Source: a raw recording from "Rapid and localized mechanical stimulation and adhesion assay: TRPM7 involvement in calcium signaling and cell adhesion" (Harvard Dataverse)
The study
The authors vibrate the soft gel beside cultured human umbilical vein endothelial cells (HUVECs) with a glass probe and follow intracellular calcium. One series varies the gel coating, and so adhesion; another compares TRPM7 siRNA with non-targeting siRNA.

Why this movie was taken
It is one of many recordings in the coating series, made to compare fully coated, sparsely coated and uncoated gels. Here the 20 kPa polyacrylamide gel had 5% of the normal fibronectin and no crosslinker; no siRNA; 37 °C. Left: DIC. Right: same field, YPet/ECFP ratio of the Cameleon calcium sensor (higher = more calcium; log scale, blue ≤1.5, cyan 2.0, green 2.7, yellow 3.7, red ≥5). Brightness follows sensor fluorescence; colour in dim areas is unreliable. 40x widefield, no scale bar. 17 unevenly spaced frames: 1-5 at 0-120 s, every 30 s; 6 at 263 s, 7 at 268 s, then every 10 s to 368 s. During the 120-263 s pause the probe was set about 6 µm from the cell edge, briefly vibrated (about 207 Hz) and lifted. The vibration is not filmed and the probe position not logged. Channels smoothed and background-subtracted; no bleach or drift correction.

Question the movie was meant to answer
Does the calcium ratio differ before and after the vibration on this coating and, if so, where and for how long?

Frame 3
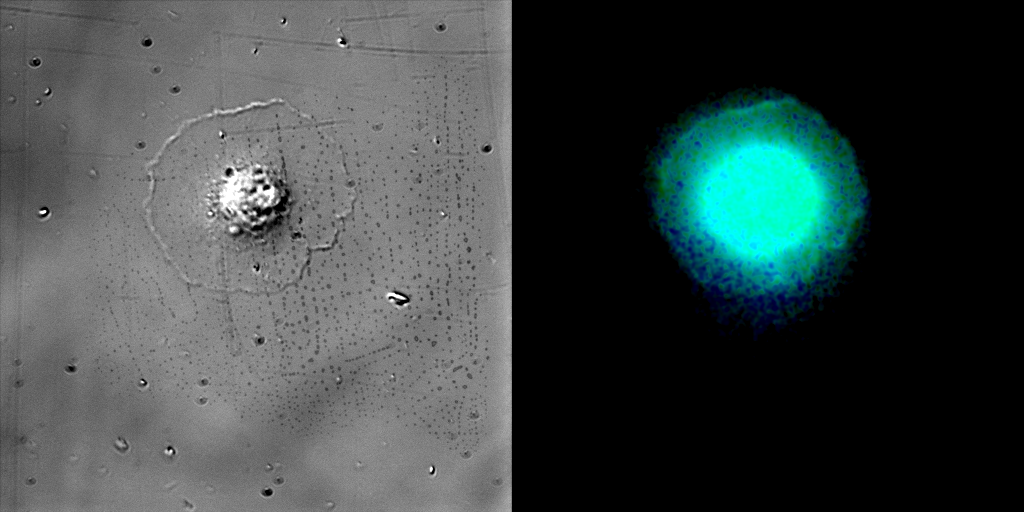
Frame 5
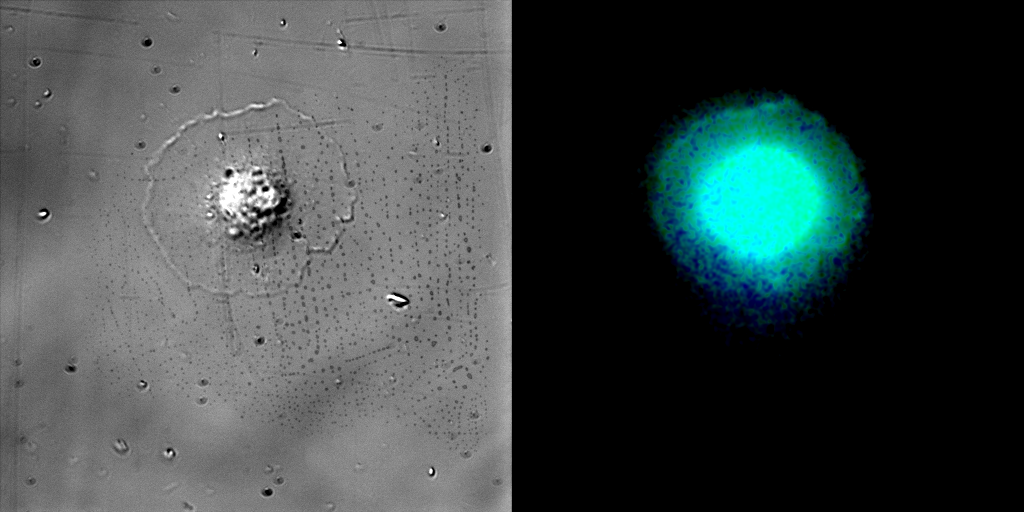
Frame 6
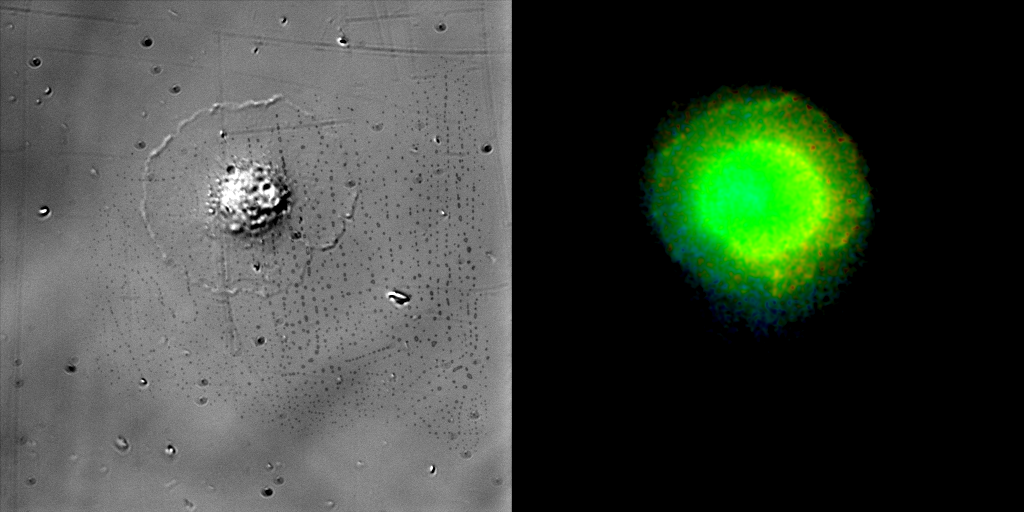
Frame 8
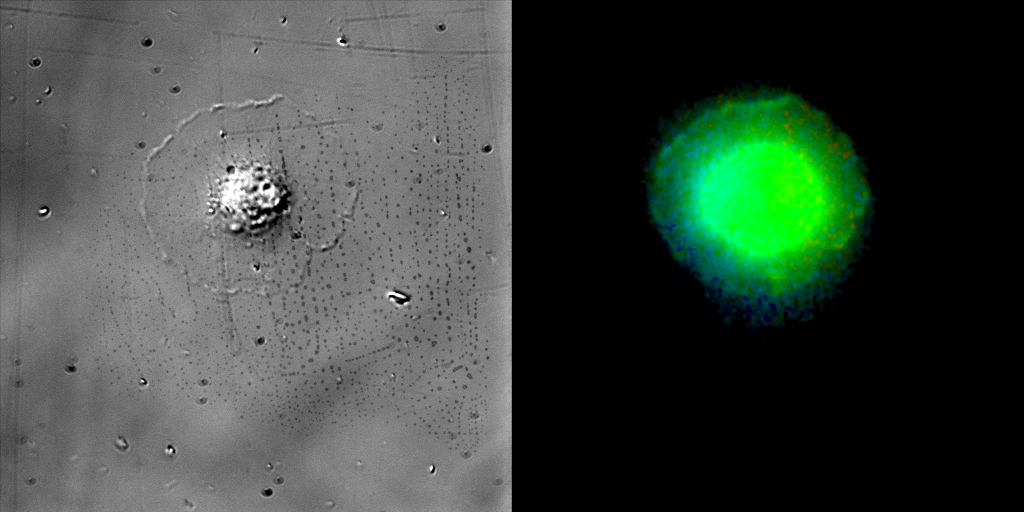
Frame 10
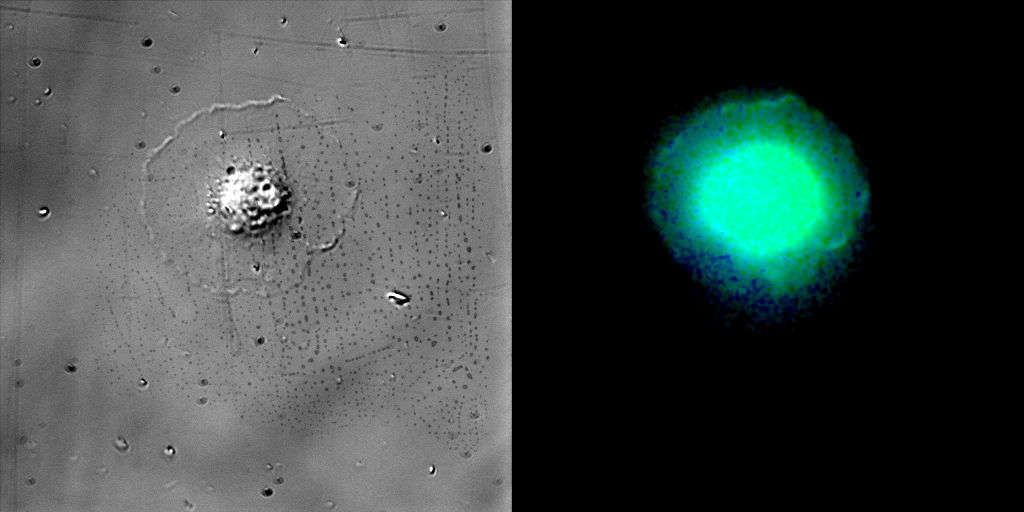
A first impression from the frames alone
The high-calcium zone shifts from lower and right rim to upper right while the lower lamella already falls. Seen: frame 6 has a high crescent along the whole right side and below; 5 s later the upper right reaches about 3.6 while the lower lamella and left rim are falling, and the right-left contrast then fades by frame 8. Known: pure diffusion cannot raise an already high region above every earlier level. Inference: the response may travel around the periphery as a regenerative wave from below toward the upper right, or a second, later source may have opened at the upper right. Two frames cannot distinguish these, and sensor lag could contribute.

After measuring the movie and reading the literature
Calcium hot spot shifts within one vibrated cell
In one of six blood-vessel cells examined, calcium kept rising in the cell's thick centre and upper right while the opposite edge was already recovering, in the first five seconds filmed after the gel beside it was shaken; the shift is real, but its cause is untested and two frames cannot show a travelling wave.

What is untested comes first. Cause and mechanism cannot be settled here: the probe position is not logged, only two or three frames cover the event, no drug was used, and none of five other cells repeats the pattern. The claim is about one cell.

Within that cell the observation is real. In the first frame after the vibration the whole lamella is high in calcium, most along the right and lower side, around a less raised body. Five seconds later the upper-right lamella has risen (3.16 to 3.53 at 30 degrees) and the lower-left has fallen (2.71 to 2.46 at 240 degrees). These changes are several times the late-frame scatter. The inner-lamella gradient turns from about -18 to +20 degrees and back to -9 by frame 8, with separated intervals; in the dimmer outer lamella the intervals overlap. The smoothed maximum was already toward the upper right in frame 6, so "shift" means the high zone as a whole, not its brightest point.

The source data were smoothed, background-subtracted and channel-aligned, so processing could in principle tilt the ratio. A channel slip would need about 3 pixels, and simulated 1-3 pixel slips leave a fine-structure mark that frame 7 lacks. A background error should grow in dim regions; the tilt does not. The specimen moved by at most 0.3 pixel. Sequential channel capture could still blur timing.

Two corrections to the first reader. The largest rise is in the cell body, which lags in frame 6 and then overtakes. And the lamellar change is a tilt of the whole cell along one axis, so a wave creeping round the rim is not supported. A front crossing the cell or a late upper-right source remains possible.

I favour, at about 50%, one global transient whose parts peak at different times. Earlier work with a similar device shows that global responses combine entry through stretch channels with PLC-dependent store release, so staggered timing is unsurprising. Against it, the body lag is absent in the five other cells, and it does not by itself explain the tilt.

In those five, the gradient direction changes by at most about 13 degrees, against 32 here on the same measure; one is too saturated to test well, and it is also the one showing a clear crossing front. One shows a weak mix of rising and falling sectors. The source paper measures one circle near the probe and describes a local transient; I found no moving peak there. New is only this within-cell redistribution, in one cell.

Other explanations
1) A release wave crossing the cell, lower/left first and upper right last (about 25%). FOR: peak order across the cell; 1 of 5 other cells has a clear front, about 130 px in 5 s, roughly 10 um/s at an inferred 0.4 um/px. At that speed this roughly 220 px cell would take about 8 s, so one or two frames. AGAINST: every sector was already raised in frame 6, no front is visible, and the gradient direction returns in frame 8. A wave following the rim is specifically not supported: no second or third harmonic.
2) A second, later source at the upper right (about 18%). FOR: frame 7 is the odd frame; the inner gradient returns to near its frame-6 direction in frame 8. AGAINST: the rise spans about 0-110 deg and is largest in the body; frame 6 already has its smoothed maximum at 46 deg.
3) Artefact (about 7%): channel offset, drift, background or haze. Offset contradicted by the fine-structure test, drift <=0.3 px, background tilt contradicted by brightness independence, haze not favoured because the rise persists at r=90-105 px (0.33 -> 0.46 at 45 deg). Sequential channel capture and sensor lag could distort timing. Raw channels were not available.

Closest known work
Nearest opened: PMC3203865: same group and sensor, a similar horizontally vibrating probe on HUVECs; 80% global and 20% local responses, global ones needing stretch-channel entry plus PLC and ER release. Same: whole-cell response with spatial gradients. Left as new: only the 5 s shift of the high side and the body-after-lamella order, in one cell.
PMC4422584 (source; opened): same cells, sensor and device; local transient near the probe; no moving peak in the passages read.
PMC4337650 (opened): laser-tweezer force and the same type of FRET sensor in human mesenchymal stem cells separates membrane entry from ER release; no moving hot zone in the passages read.
PMC3531288 (abstract only): mechanically triggered calcium waves along endothelial cell chains; between cells, not within one.
Isshiki et al. on endothelial waves starting at caveolin-rich edges is recalled from memory only; the id tried was not in the open collection and a search did not return it.

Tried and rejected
Drift: rejected (<=0.3 px between frames 6-8). Channel offset: rejected with simulated 1-3 px shifts as positive controls. Background tilt: rejected, no 1/brightness dependence. Haze from the body alone: not favoured. Locating the probe from residual gel displacement: failed; tile displacements mix fixed dirt with specimen. Rim-following wave: not supported. 'Diffusion cannot do this': not decisive, because 263-268 s is unsampled, entry may continue, and the ratio is uncalibrated. Body lag as a general feature of these cells: not supported (0 of 5). My earlier statement that a front would cross this cell within one frame gap was wrong: about 8 s.

